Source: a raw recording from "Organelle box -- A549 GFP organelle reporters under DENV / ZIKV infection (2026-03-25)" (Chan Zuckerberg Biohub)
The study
Live A549 human lung adenocarcinoma cells, each well carrying one GFP-tagged organelle marker (NPM1, H2BC21, ACTB, SLC3A2 or G3BP1), were imaged in 3D on a spinning-disk confocal in two uninfected wells, a Dengue-virus well and a Zika-virus well.

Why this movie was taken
It is one of nine fields from the Zika well (D1) with the NPM1 marker, part of a systematic collection comparing organelles across conditions; it was not chosen for any event. Left: GFP-tagged NPM1, a nucleolus marker, as a maximum projection that may not span the cells' whole depth (gamma 0.7, fixed contrast, brightest parts can saturate). Right: label-free phase, one plane, reconstructed from brightfield. 0.353 µm per pixel. Only 4 frames, at 0, 6, 12 and 18 h after the first; filming began a few hours after virus was added, exact delay and dose not given. No channel shows which cells are infected. Cells can move, divide or detach unseen between frames. Bleaching, drift and focus are uncorrected. Fields of one well may overlap and are not independent replicates.

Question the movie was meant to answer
Do the GFP-NPM1 pattern, nuclear shape, or the number and appearance of the cells change over 18 h in the Zika well, and does any change differ from uninfected and Dengue wells?

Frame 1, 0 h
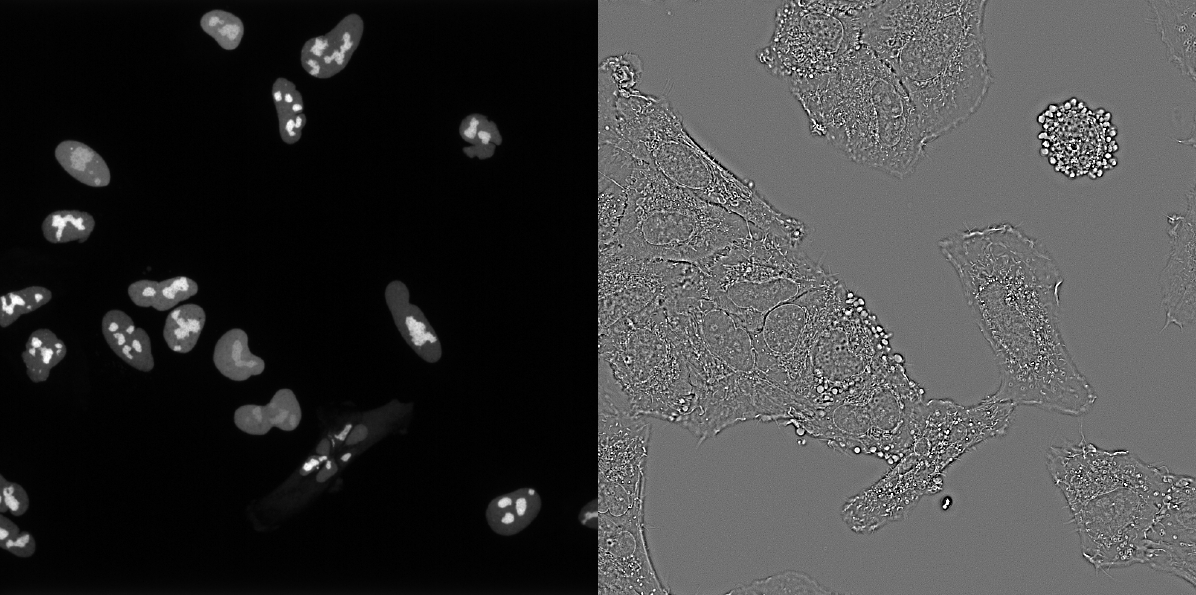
NPM1 is an abundant protein of the nucleolus's outer granular component, where it helps assemble ribosomal subunits. It binds ribosomal RNA and proteins, exchanges constantly with the nucleoplasm and shuttles to the cytoplasm, so its distribution reports nucleolar state: in other work, blocking rRNA synthesis and other stresses release much of it into the nucleoplasm [PMC5133708]. Zika virus replicates on ER membranes in the cytoplasm, but in neurons its capsid protein reaches nucleoli, and in infected neural progenitors nucleolar NPM1 fell by about 40% relative to nucleoplasm [PMC5709411], so infection could affect nucleoli directly or through general stress and death.

At this start, already hours after virus was added, most A549 cells look intact, spread in flat islands, with NPM1 concentrated in several irregular, often joined nucleoli over a dim nucleoplasm, as expected of active, growing cells. The population is not uniform, though. Four or five nuclei hold NPM1 only about twofold above a relatively bright nucleoplasm, against four- to sixfold in most; two of these, one kidney-shaped and one bilobed, belong to cells at the island margin bordered by blebs or vesicles. Their total nuclear GFP is ordinary, so the protein is differently partitioned rather than scarce. Uninfected wells contain such nuclei too, so they are not a sign of Zika by themselves. A neighbouring narrow cell has GFP through its cytoplasm and a nucleus in several pieces, suggesting a compromised nuclear envelope. A separate cell has rounded and blebbed around a lobed nucleus, but its nucleoli are as well contrasted as its neighbours', so it is stressed or poorly attached rather than clearly dying.

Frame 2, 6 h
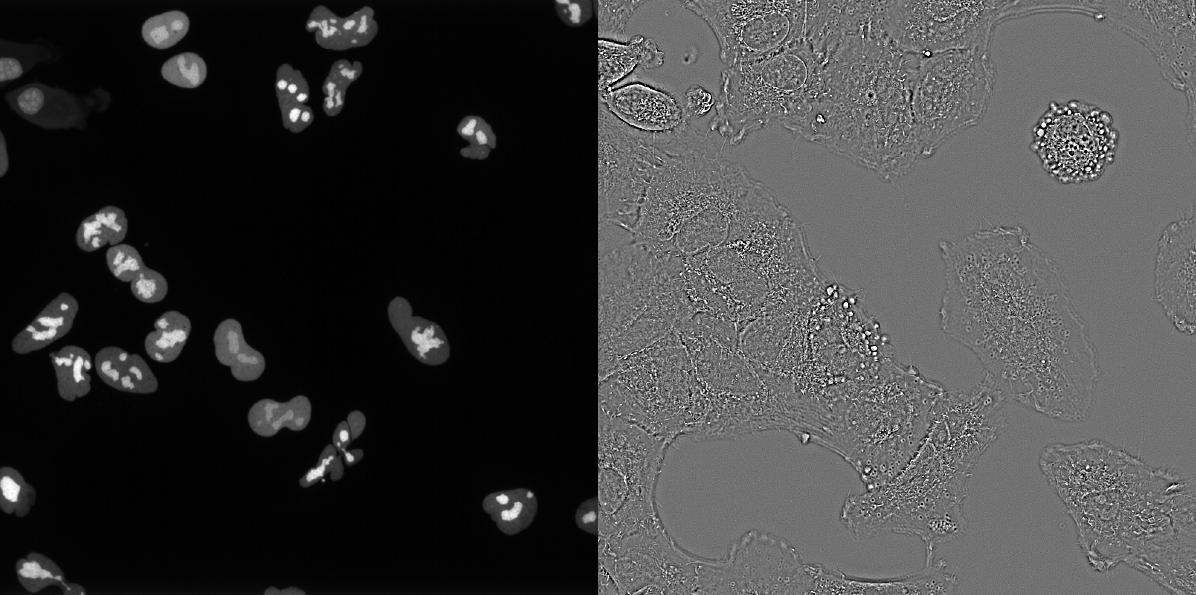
By 6 h most A549 cells still keep NPM1 concentrated in bright, irregular nucleoli, so there is no field-wide nucleolar collapse. The kidney-shaped and bilobed nuclei keep their weak nucleolar contrast, about twofold, while their cells stay attached and the bubbling along the lower one's margin subsides, so this looks like a tolerated state rather than imminent death. Low reporter expression does not explain it, because each nucleus holds as much total GFP as typical neighbours.

The narrow cell has lost its cytoplasmic GFP and spread wider, although its nucleus remains in pieces. A temporary envelope rupture that resealed, with NPM1 re-imported, fits this best. Recent mitotic exit is less likely, because the cell was already a lone spread cell with discrete nuclear pieces at 0 h, without a matching sister.

At the upper left, two compact, phase-bright neighbouring cells now have faint GFP in the cytoplasm; the clearer one has a small round nucleus with mottled NPM1. They are probably daughters just out of mitosis, still re-importing NPM1 and rebuilding nucleoli. Uninfected wells contain pairs with the same compact shape, cytoplasmic GFP and mottled small nuclei, so this appearance is not evidence of dying or of Zika. The blebs beside them leave some doubt.

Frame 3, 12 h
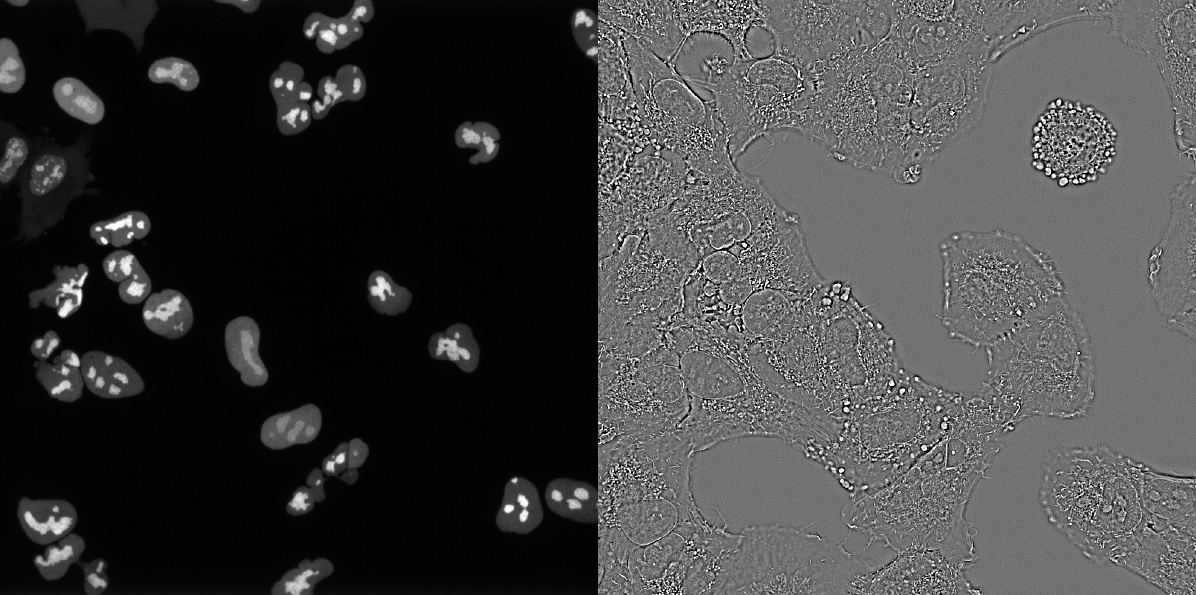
The Zika-well population is still able to divide: where one isolated spread cell with a single nucleus sat at 6 h, two adjoining cells now share a border, each with a smaller nucleus and bright nucleoli. The projected nuclear area went from about 260 µm² to about 145 and 165 µm². Mitosis itself fell between frames, but this is the best explanation, and both daughters have rebuilt NPM1-rich nucleoli.

At the upper left, the compact cells have given way to spread ones, a pair of nuclei with many small nucleolar patches, at least one in a cell with faint cytoplasmic GFP. Another spread cell at the top edge also has GFP in its cytoplasm. The mottled pair is probably newly divided. It may not be the pair seen at 6 h, because comparable pairs in uninfected fields had cleared cytoplasmic GFP within one 6 h interval.

Other nuclei are more deformed. Within the left island, one that was probably a smooth oval at 6 h is now crumpled and jagged but keeps intense NPM1, perhaps squeezed or pulled by its cytoskeleton; nearby, a small nuclear body with its own nucleoli lies beside a lobed nucleus.

The kidney-shaped and bilobed nuclei stay weakly contrasted. The kidney-shaped one's two nucleoli now look joined, and the bilobed one has lost most of its notch and become nearly oval, so a nuclear indentation can reverse while the NPM1 pattern stays the same. Bubbling has returned around the lower cell, so it fluctuates. The rounded cell persists. None of this identifies infection.

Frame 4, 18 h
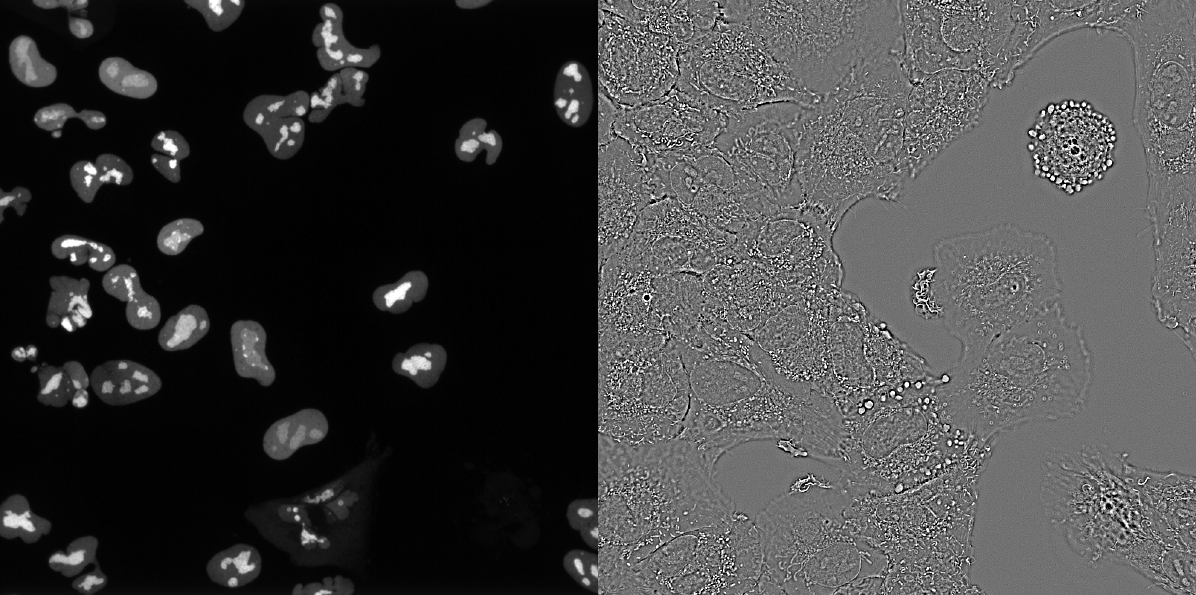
More of the nuclei are now deeply indented, lobed or in pieces, and this is the field's main change. At the top, neighbouring nuclei have become strongly lobed; at the upper left one is drawn into two lobes joined by a thin bridge, with a small body beside it, and another is split by a cleft. The small nuclear body in the left island has shrunk from about 64 to 38 µm² and divided into two beads. In this field roughly 11 of 25 measurable nuclear outlines are clearly concave, against 3 of 16 at 0 h. In other cells, Zika and Dengue gather the ER into a compact body beside the nucleus, and in Zika infection it typically distorts the nucleus into a bean shape by 24 h [PMC8699624]. That is a plausible cause here, but crowding, migration and abnormal division are others.

One cell has probably died by losing membrane integrity. The cell in the lower-right pair that had bright nucleoli at 12 h has lost over 90% of its GFP, while its body remains attached as a dense, granular remnant. Leakage of NPM1 through a permeabilised membrane fits better than mitosis, which would disperse GFP but retain it.

At the lower island margin, a cell with a nucleus in pieces has GFP through its cytoplasm again. It lies against the bilobed-nucleus cell, as the narrow cell always has, so it is probably the same one, and the recurrence favours repeated nuclear-envelope rupture and repair. In other cells, misshapen, blebbed nuclei rupture repeatedly [PMC13761373].

The crumpled nucleus has broadened, so its deformation was partly reversible. Each daughter still has one dominant nucleolus, now more compact and brighter. The kidney-shaped nucleus has small bright NPM1 foci over weak nucleoli, perhaps local nucleolar reorganisation; the other weak one is little changed. Most cells still retain nucleolar NPM1.

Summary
NPM1 gathers in the nucleolus by binding ribosomal RNA and proteins while exchanging with the nucleoplasm, so its pattern reports nucleolar state and, when it spreads or vanishes, nuclear-envelope or plasma-membrane integrity. From 0 to 18 h most A549 cells kept NPM1 in bright, irregular nucleoli, while the island spread and filled in. The main change was in nuclear shape: indented, lobed or fragmented nuclei became more common by 18 h. Between 6 and 12 h an isolated cell apparently divided; each daughter had one dominant nucleolus by 12 h, more compact at 18 h. Compact pairs with cytoplasmic GFP were probably other recent divisions. Two marginal cells kept weak nucleolar contrast throughout, despite fluctuating blebs or vesicles, while one of their nuclei changed from bilobed to oval. A cell with a nucleus in pieces had cytoplasmic GFP at 0 h, none obvious at 6 and 12 h, and probably the same cell had it again at 18 h, suggesting repeated envelope rupture and repair. A crumpled nucleus at 12 h had broadened by 18 h. One lower-right cell lost over 90% of its GFP between 12 and 18 h and probably died. A rounded, blebbed cell persisted throughout with nucleoli.

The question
Partly answered, by comparing this field with a second Zika field, one Dengue field and three uninfected fields. GFP-NPM1 pattern: no general redistribution. The typical nucleolus-to-nucleoplasm contrast stayed about 4.4 to 5.5, with no downward trend and nothing like the roughly 40% fall reported in Zika-infected neural progenitors [PMC5709411]. Weakly contrasted nuclei occur in uninfected wells as well, so they are not specific to Zika. Nuclear shape: clearly concave outlines rose from 7 of 34 at 0 h to 23 of 54 at 18 h in the two Zika fields, and from 1 of 9 to 11 of 30 in the Dengue field, but stayed low in the uninfected fields (3 of 31, then 5 of 57). The 18 h Zika excess held whichever brightness or concavity cutoff was used; touching nuclei add some error. It is therefore a change shared by both virus wells rather than special to Zika. Each virus is one well, so this is suggestive, not proof, and no channel identifies infected cells. Number: nuclear objects here rose from about 22 to 35, through division, entry from the sides and some fragmentation; numbers rose in every well. Appearance: granular, GFP-poor cell remnants appear in both Zika fields by 18 h and are not evident in the uninfected fields, but they are too few to give a death rate.

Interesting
1. Nuclei become indented or lobed late, while NPM1 stays in nucleoli. In infected SNB19 cells, Zika and Dengue reorganise the ER into a compact viral compartment beside the nucleus, and in Zika infection the nucleus turns bean-shaped [PMC8699624]; in A549 cells Zika replication vesicles cluster on one side of the nucleus by 24 h [PMC13288479]. The same mechanism could act here. Confidence is moderate for the shape change, low for its cause. Viral-antigen, ER and lamin staining of the same cells would test it.

2. Recurrent cytoplasmic GFP in a cell with a fragmented nucleus could mean that weak nuclear envelopes rupture and reseal. Confidence is moderate, because identity across 6 h gaps rests on the cell's unchanged neighbour and fragmented nucleus. Imaging every few minutes with an NLS reporter, cGAS or BAF, and lamin staining would test this.

3. Weak nucleolar contrast persists for 18 h in two nuclei whose total GFP is ordinary, so NPM1 is partitioned differently rather than under-expressed. The same state in uninfected wells suggests a stable subpopulation. Nascent-RNA labelling with endogenous NPM1 and fibrillarin staining would show whether rRNA synthesis differs.

4. The rounded, blebbed cell keeps nuclear NPM1 for 18 h, whereas the lower-right cell loses GFP while staying attached. These may be prolonged rounding and lytic death. Confidence is moderate for the contrast, low for mechanism. Membrane-impermeant dye, annexin V and caspase reporters could test it.

